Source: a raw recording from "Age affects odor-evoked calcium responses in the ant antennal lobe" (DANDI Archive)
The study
The authors image calcium in the antennal lobe of living clonal raider ants (Ooceraea biroi), about two weeks or two months old, during general odorants, alarm pheromones or paraffin oil solvent, asking whether odour coding differs with age.

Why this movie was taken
It is one of many recordings in that comparison, not chosen for its content and possibly uneventful. A 60-day-old worker receives 48% ethanol (v/v in paraffin oil), a general odorant, triggered from 2.4 to 7.4 s. GCaMP6s reports calcium in Orco-positive olfactory sensory axons in the glomeruli. Right antennal lobe, two-photon; up is lateral, right anterior, though the picture may be rotated or mirrored. Top row: mean of 4 planes 25-70 µm deep; bottom: 4 planes 85-130 µm. Left: fluorescence, with separate contrast per row. Right: dF/F against the first 3 volumes (dark grey none, brighter a rise, black a fall). 40 volumes, 1.21 s apart, 0 to 47.18 s; 0.385 µm per pixel. Only 8 of 33 planes are used, so some glomeruli are missed. Planes are aligned in x and y only: depth shifts can cause flicker or lobe-wide mottling, and bleaching slow dimming.

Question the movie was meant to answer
Does fluorescence in the antennal lobe change around the ethanol stimulus, and if so where, when and in which direction?

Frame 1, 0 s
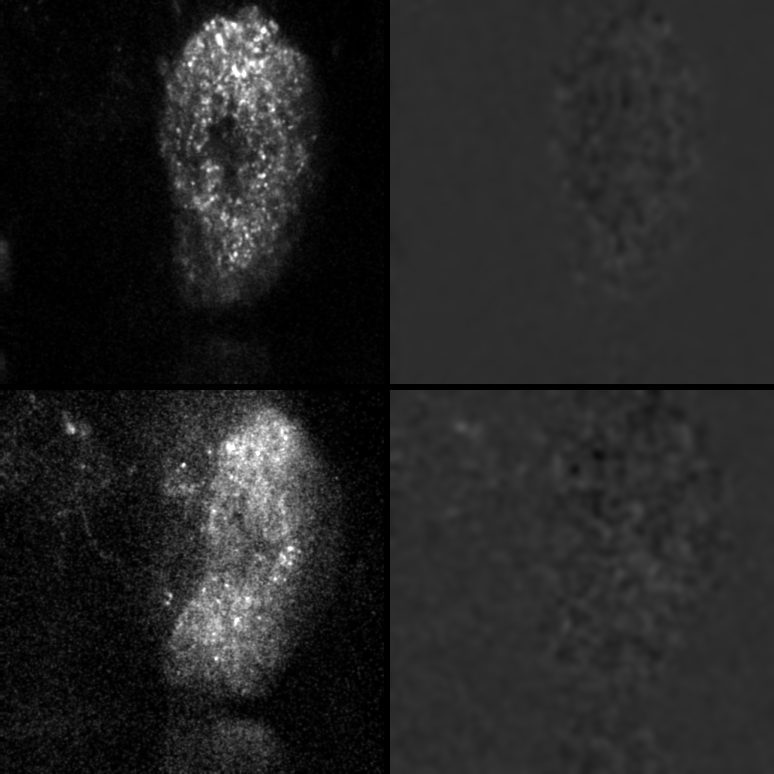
The antennal lobe is the ant's first olfactory relay, and here it is at rest, about 2.4 s before the ethanol trigger. Sensory neurons in the antenna send axons into this lobe, where those sharing a receptor typically converge on one glomerulus and synapse with projection neurons and local interneurons. Clonal raider ants have roughly 500 glomeruli, and in earlier work single odours recruited only small subsets. Orco is the co-receptor that odorant receptors need to form ion channels. Odour opens these channels, the axons fire, and calcium enters their terminals, where GCaMP6s reports it; the signal is therefore sensory input, not the lobe's output.

Resting GCaMP6s already outlines the axon-filled neuropil. The superficial planes hold dense bright puncta, probably axon varicosities or terminals, around a darker core with few labelled axons; the deeper planes look hazier, probably because tissue scatters light. Resting brightness mixes indicator amount with calcium, so the brightest regions need not be the most active.

Relative to baseline, neither depth shows a glomerulus-sized rise, only fine mottling. This volume belongs to its own baseline, so steady spontaneous firing would not show. Ethanol now tests whether particular glomeruli gain or lose calcium in this old worker.

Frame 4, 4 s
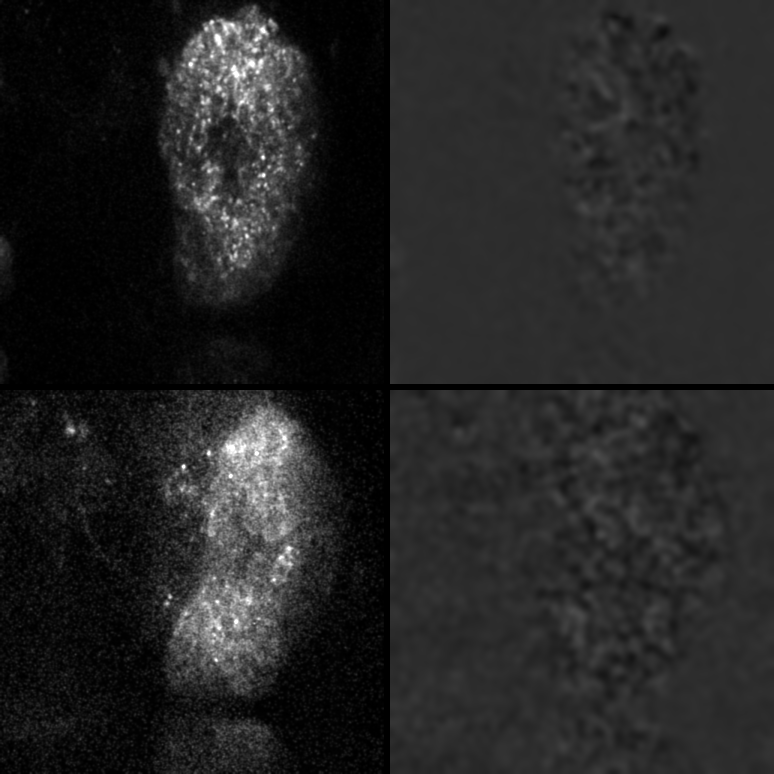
About 1.2 s after the ethanol trigger, the superficial sensory axons show no clear odour response: no glomerulus-sized patch of GCaMP6s rises or falls there. Deeper, a faint patch near the posterior-medial edge stands about 7 to 10% above baseline. It could be a few co-tuned axons beginning to gain calcium, but one volume so soon after the trigger cannot separate that from chance.

Elsewhere a fine grain of small rises and falls grows across the whole lobe, with a few darker specks at the lateral end of the superficial planes. Axons sharing a receptor should gain calcium together and light up one compact glomerulus, so this scattered pattern more likely reflects noise and perhaps a slight depth shift. The superficial core keeps its size and the deep axon pattern matches the start as well as the baseline volumes match each other, so any shift is small. This is also the first volume outside the baseline, so some extra mottling is expected.

The superficial absence is not yet informative. Vapour probably needs time to reach the antenna after the trigger, and GCaMP6s takes a few hundred milliseconds to brighten. Responding glomeruli could also lie in the planes not shown.

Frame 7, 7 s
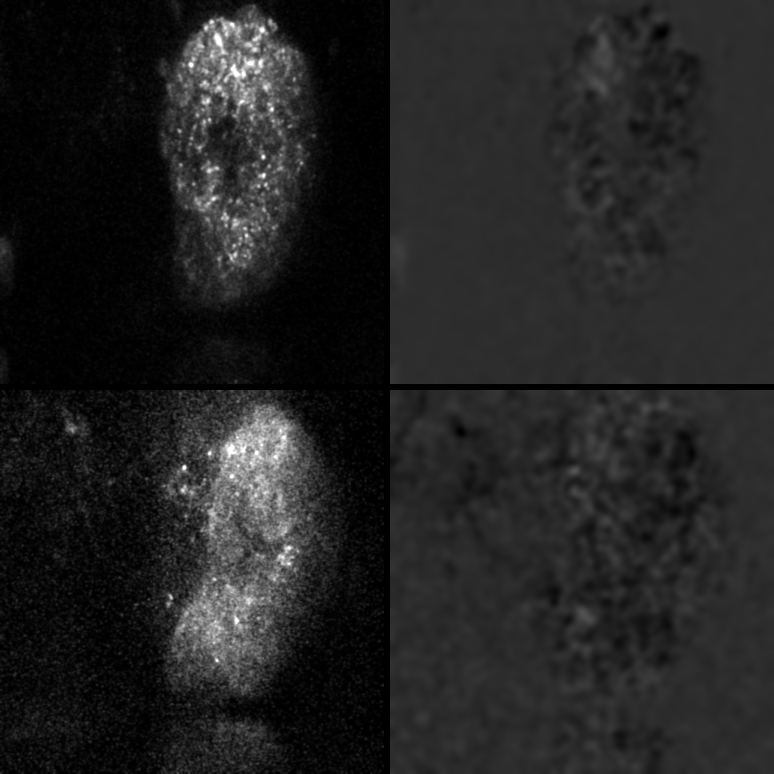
The axons now give the first plausible odour response. In the superficial planes, toward the lateral end on the posterior side, GCaMP6s stands about 6% above baseline at 5 s, 10% at 6 s and 11% now, in an elongated patch about 9 by 22 µm, while most surroundings are flat or falling. Most of the patch brightens together and its varicosities largely keep their arrangement, as when co-tuned axons in one glomerulus, or a few neighbours, gain calcium through ethanol-opened receptor channels; displacement should rearrange them. In this ant's other ethanol trial the same spot rose about 6%, and there and in two other ants stronger superficial lateral-posterior rises also built over several seconds. The slow climb therefore does not count against odour, but the weakness does, because small tissue movements could add to it.

The deep posterior-medial patch stays in place at about 7 to 9%, a second candidate, although that other trial of this ant lacks it. Scattered falls grow, especially along the anterior side at both depths, more likely through depth drift and bleaching than widespread inhibition. Whether the lateral patch decays after odour offset will help test the response reading.

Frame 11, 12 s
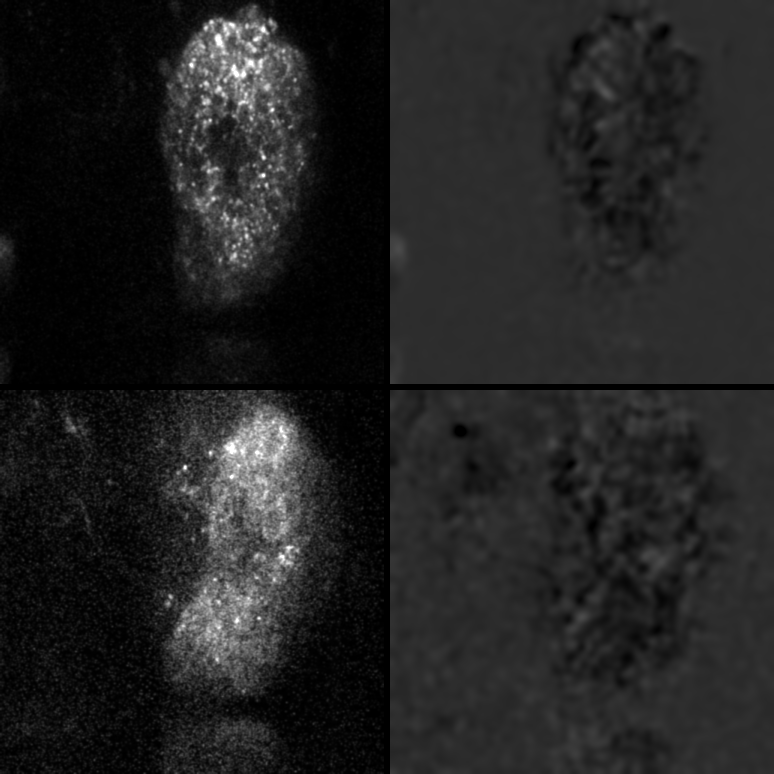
After ethanol's trigger ends, the candidate response in the lateral-posterior superficial axons fades gradually. Their GCaMP6s is still about 10% above baseline at 8 s and 9% at 10 s, then 7% at 11 s and about 4% by 12 s, when it breaks into thin streaks among dark specks. A decline over several seconds fits odour leaving, receptor channels closing and terminals clearing calcium. In projection neurons of another ant, many odour responses also took several seconds to return to baseline [PMC2841603]. The late streaks paired with dark specks are what displaced varicosities would give, so movement probably shapes the end of the signal.

The deep posterior-medial rise stays in the same place at about 5 to 9% until 11 s and weakens by 12 s, with the pattern of axons inside it little changed, so it also has plausible odour timing. A second deep rise appears near 8 s on the anterior side and persists faintly. It could be lingering vapour or slow calcium clearance, but it lies beside bright puncta, where small movements mimic signal.

Falls deepen along the posterior side at both depths. The fine process outside the deep lobe meanwhile comes more sharply into view, so a depth shift is probably responsible, perhaps with bleaching, rather than inhibition.

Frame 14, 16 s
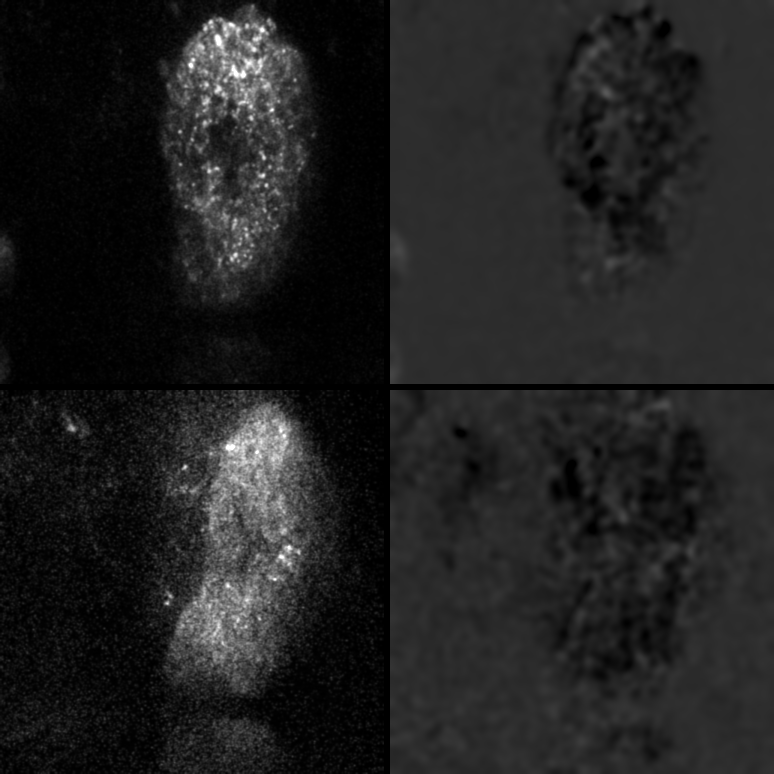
The sensory axons show no new odour response 5 to 9 s after the trigger ended, and what remained of the candidates mostly dissolves. The deep posterior-medial rise is a faint curved outline at 13 s and lost by 15 s, with a dark streak now beside it. That could be slow calcium clearance or the tissue shifting out of plane. The deep anterior rise breaks into spots, becomes oblique streaks at 15 s and is nearly gone at 16 s. Calcium in a glomerulus should decay without changing shape, so my 12 s suggestion of lingering vapour now looks less likely than movement of the neighbouring bright varicosities. The superficial lateral axons keep only faint streaks and grain.

GCaMP6s falls deepen instead, most strongly in a superficial posterior-medial cluster and along the deep anterior-lateral margin. Inhibition below resting firing could lower calcium there. However, the fine process outside the deep lobe has partly faded again, so continued depth drift, perhaps with bleaching, is the simpler explanation.

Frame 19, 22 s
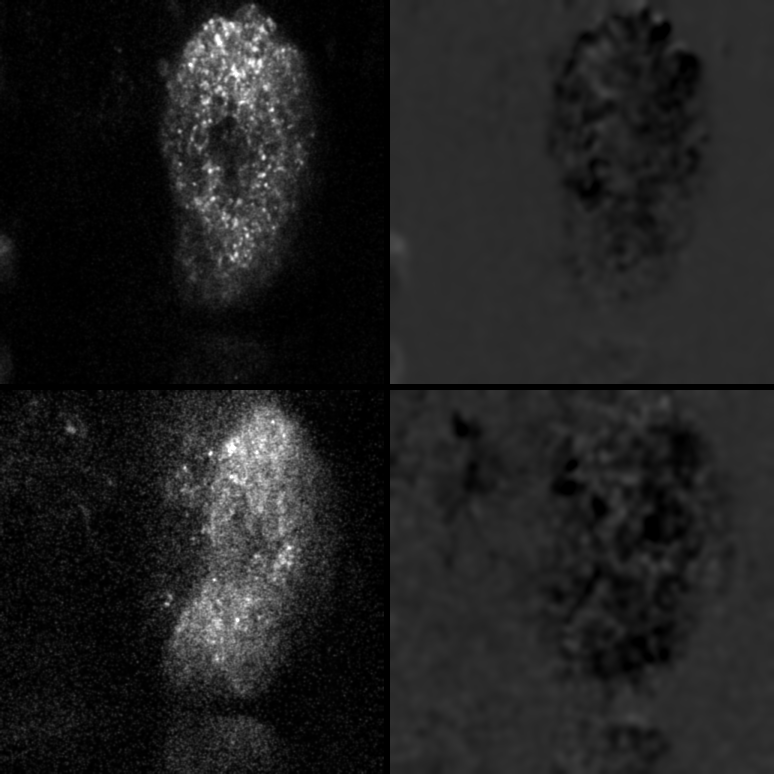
The sensory axons remain without an odour response 9 to 15 s after the trigger ended: no compact GCaMP6s rise builds and holds at either depth, and the earlier lateral-posterior candidate does not return. Small deep rises flicker among the falls and change shape from one volume to the next, unlike calcium shared by the axons of one glomerulus.

The falls now separate into two kinds. A pair of deep posterior spots stays dark throughout, as do specks outside the lobe, which fits varicosities or processes displaced from the imaged depth, perhaps with bleaching. Others change: a thin deep posterior-medial streak almost vanishes at 17 s and returns, while the superficial posterior-medial cluster shrinks by 22 s. Bleaching should not reverse like this, so small depth movements are more likely.

At 22 s a compact deep anterior fall appears beside bright puncta, and the deep medial end darkens. Reduced spontaneous firing could do this, but one volume this late cannot link it to ethanol.

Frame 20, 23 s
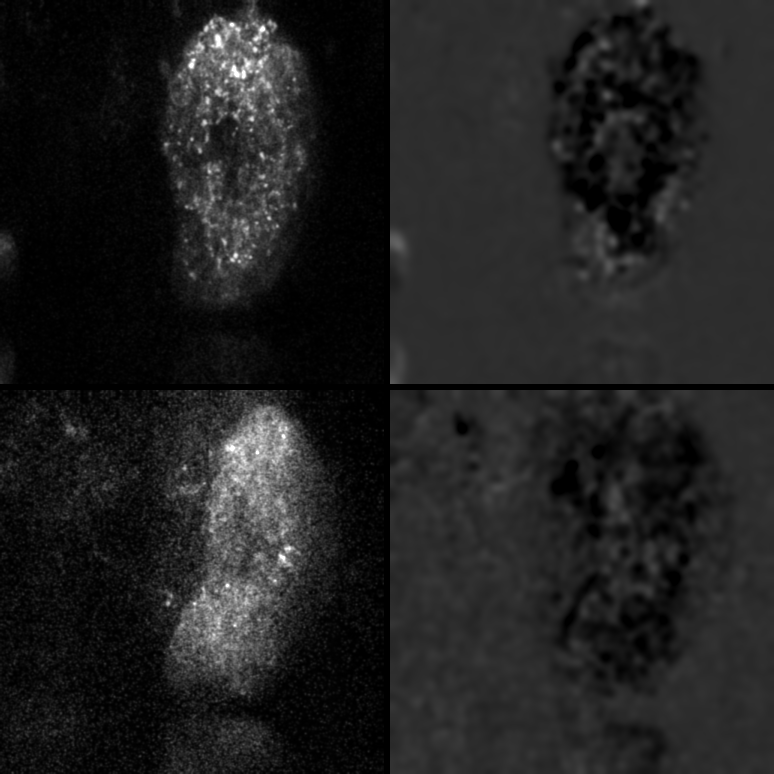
The brain has probably moved in depth within the last second or so, carrying different axon varicosities into the imaged planes; this does not look like a change in firing. In the superficial planes, GCaMP6s falls abruptly in a ring around the dark core, while the core itself changes little and small rises edge the medial end. The bright puncta there are rearranged and sparser, and a process appears at the lateral tip. Deeper, many fine puncta vanish and the neuropil looks smoother.

Inhibition could lower calcium in many glomeruli, but it should dim the axons in place rather than change which structures are visible. The suddenness also rules out bleaching as the main cause, and ethanol's trigger ended about 16 s ago. A body or muscle movement in the living ant may be responsible. The compact deep anterior fall seen at 22 s has largely gone, so it was probably movement too.

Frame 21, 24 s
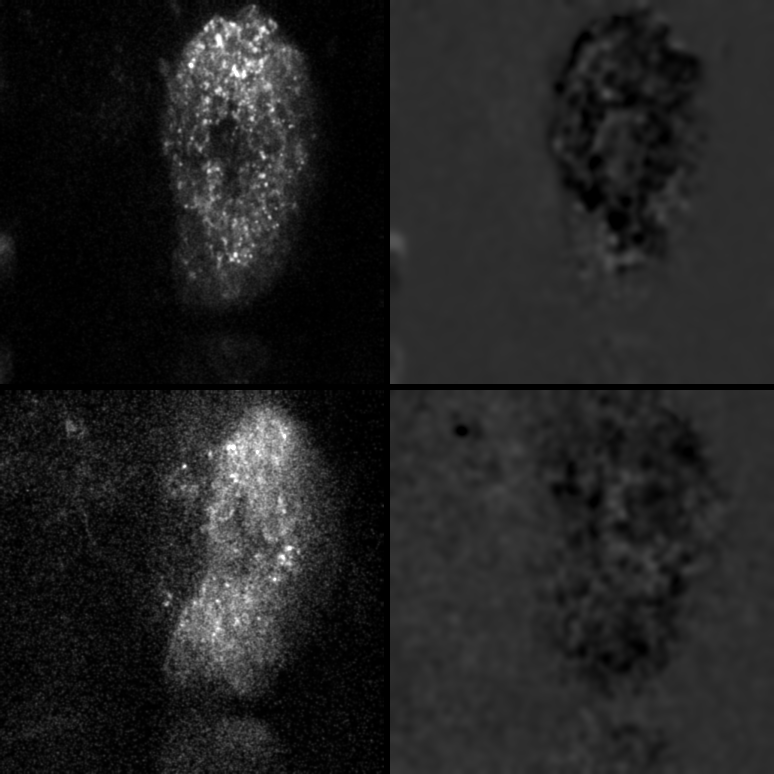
The brain has probably settled partway back toward its earlier depth, so axon structures displaced a second ago are returning; the axons show no new odour response about 17 s after the trigger ended. Deeper, fine puncta and short processes reappear in neuropil that had looked smooth, and the dark posterior-medial streak largely vanishes. In the superficial planes, the process at the lateral tip retreats, and both the ring of GCaMP6s falls around the core and the small medial rises weaken. Structures and signal reversing together, at both depths, within one volume supports movement over inhibition.

The recovery is incomplete: much of the ring stays below baseline, so residual displacement, perhaps with bleaching, remains. The deep posterior dark spots, which I called persistent at 22 s, now shrink and break up, so they too depend at least partly on depth. Small deep rises near the anterior bright puncta stay patchy, without a glomerulus-like shape.

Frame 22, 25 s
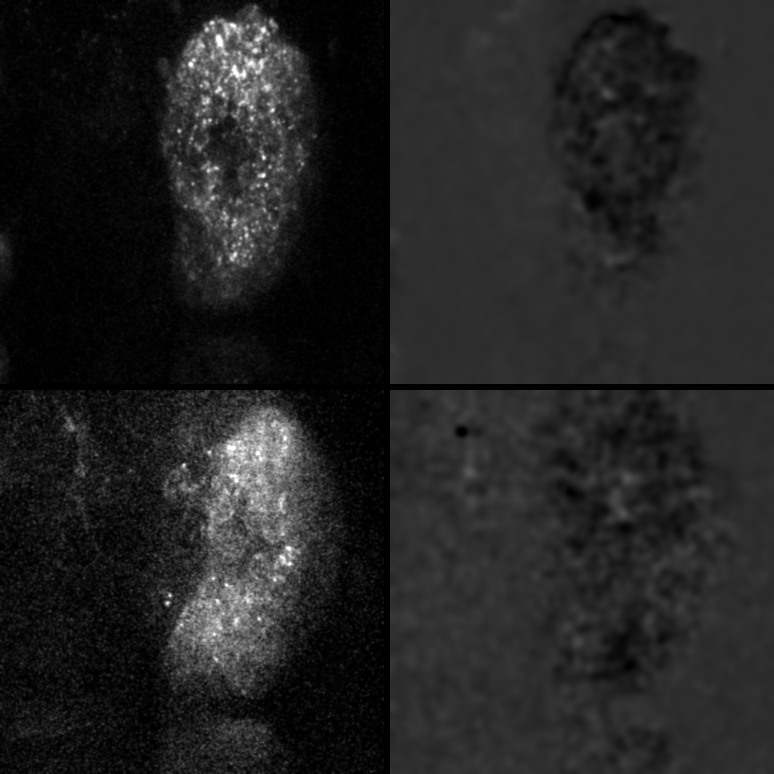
The superficial axons have now largely returned to the depth where they started, while the deep tissue is still shifted; the axons show no new odour response about 18 s after the trigger ended. In the superficial planes the ring of GCaMP6s falls around the dark core becomes shallower and finer, and most of the dark spots on its posterior side fade. Varicosities there match the starting view better than at any time since about 10 s, yet fluorescence stays roughly 10% lower, so bleaching probably explains much of the remaining deficit. A general drop in resting calcium would look similar.

The deep planes do not simply return to their starting view. The lateral stretch of the fine process posterior to the lobe appears as a faint rise, so that part was mostly out of focus during the baseline. Within the lobe, the anterior-lateral dark spot fades while the medial falls regroup into a patch and thin streaks. A small central rise narrows to a crooked line, unlike a filled glomerulus. Inhibition would not bring a process outside the lobe into view, so movement, perhaps with some tilt between depths, explains this better.

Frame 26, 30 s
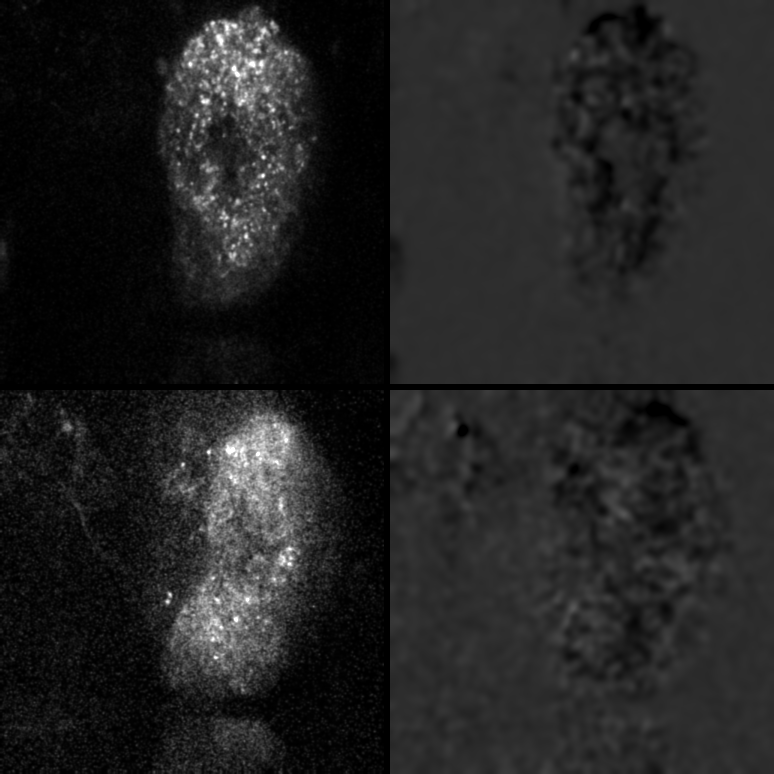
The lateral end of the lobe has probably shifted or tilted, and the sensory axons still show no odour response 18 to 23 s after the trigger ended. GCaMP6s falls build along the lateral margin from about 27 s in the superficial planes and 29 s in the deep ones, where they merge by 30 s into a sharp arc as the lobe's lateral edge draws slightly inward. An edge-hugging crescent is what axon-filled neuropil leaves when it moves out of the imaged space; inhibition should instead fill whole glomeruli. Different stretches of the fine posterior process also come into focus, while the deep medial falls soften, so the motion is not uniform.

In the superficial planes, falls beside the core regroup into coarser streaks. The small deep central rise persists but keeps changing shape. A faint curved rise of about 5 to 9% appears at the deep posterior-medial margin at 29 to 30 s, where the earlier candidate lay. The axon pattern there now matches the baseline poorly, so new structures have probably moved in. A rise at this spot is therefore not by itself a sign of ethanol.

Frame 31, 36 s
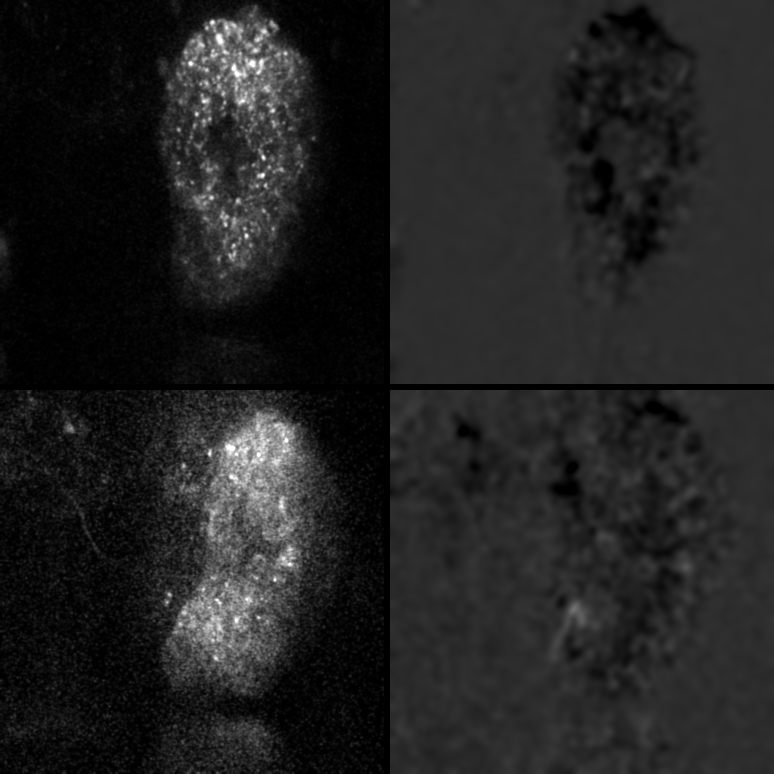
The deep sensory axons probably continue to move through the imaged depth, although a local, spontaneous calcium rise is possible at the posterior-medial edge. The faint curved GCaMP6s rise there is still only about 10% at 31 s, becomes a clear patch of about 17% at 33 s and reaches about 22% by 36 s. It becomes clear some 25 s after the trigger ended, far too late for a simple ethanol response. Its persistence would suit axons of one glomerulus firing together. However, the pattern of axons inside the patch no longer matches the baseline, and by 35 s it has a thin tail running along the lobe margin, as a shifting edge would leave.

Nearby changes also favour movement. The deep posterior dark spots return and deepen from 31 s while the bright processes there fade from view, and the fine process outside the lobe loses its medial stretch. In the superficial planes, falls posterior to the core and toward the medial end sharpen from 35 s, without any compact rise. The lateral crescent persists but breaks up, so displacement still varies across the lobe.

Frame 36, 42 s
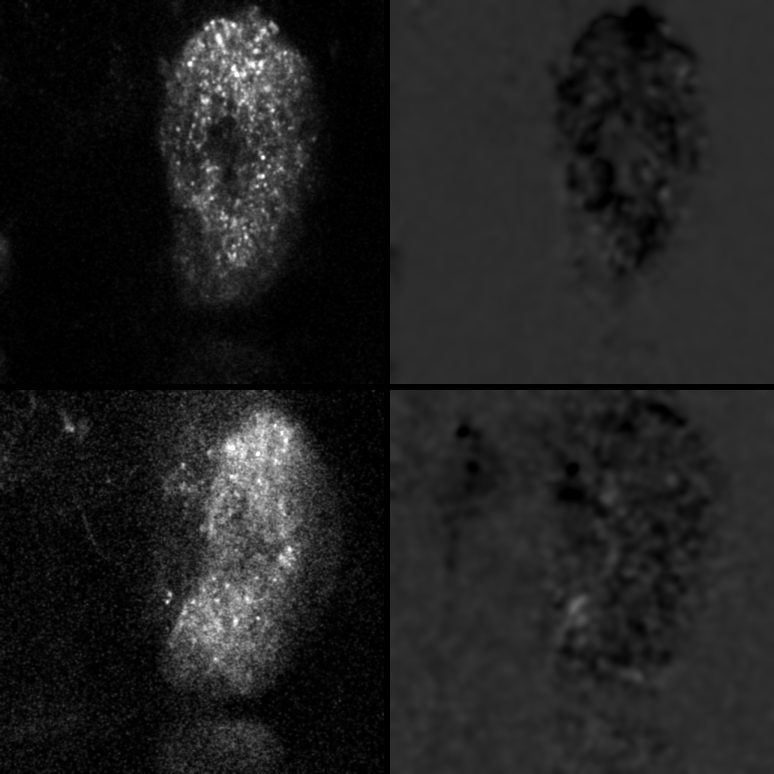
The sensory axons still show no ethanol-linked change 30 to 35 s after the trigger ended, and residual depth movement, perhaps with bleaching, probably shapes most of what differs from baseline. The one lasting GCaMP6s rise is the deep posterior-medial patch, clear for about 9 s. It weakens and spreads at 38 to 39 s, sharpens at 40 s and holds at about 15 to 18% through 42 s, while its tail along the margin is gone. Staying in place without that tail leaves slow spontaneous calcium in a few axons possible. However, its outline keeps changing between a blob, a wedge and an oblique streak, and the axon pattern inside it still differs from the baseline, so varicosities shifting into focus remain the likelier cause.

The deep posterior dark spots merge at 38 s and separate again, and a dark streak forms beside the fine process outside the lobe, both as displaced structures would. A small anterior rise at 40 s, near bright puncta, does not last. In the superficial planes, falls spread along the posterior-lateral side without a glomerulus-like rise.

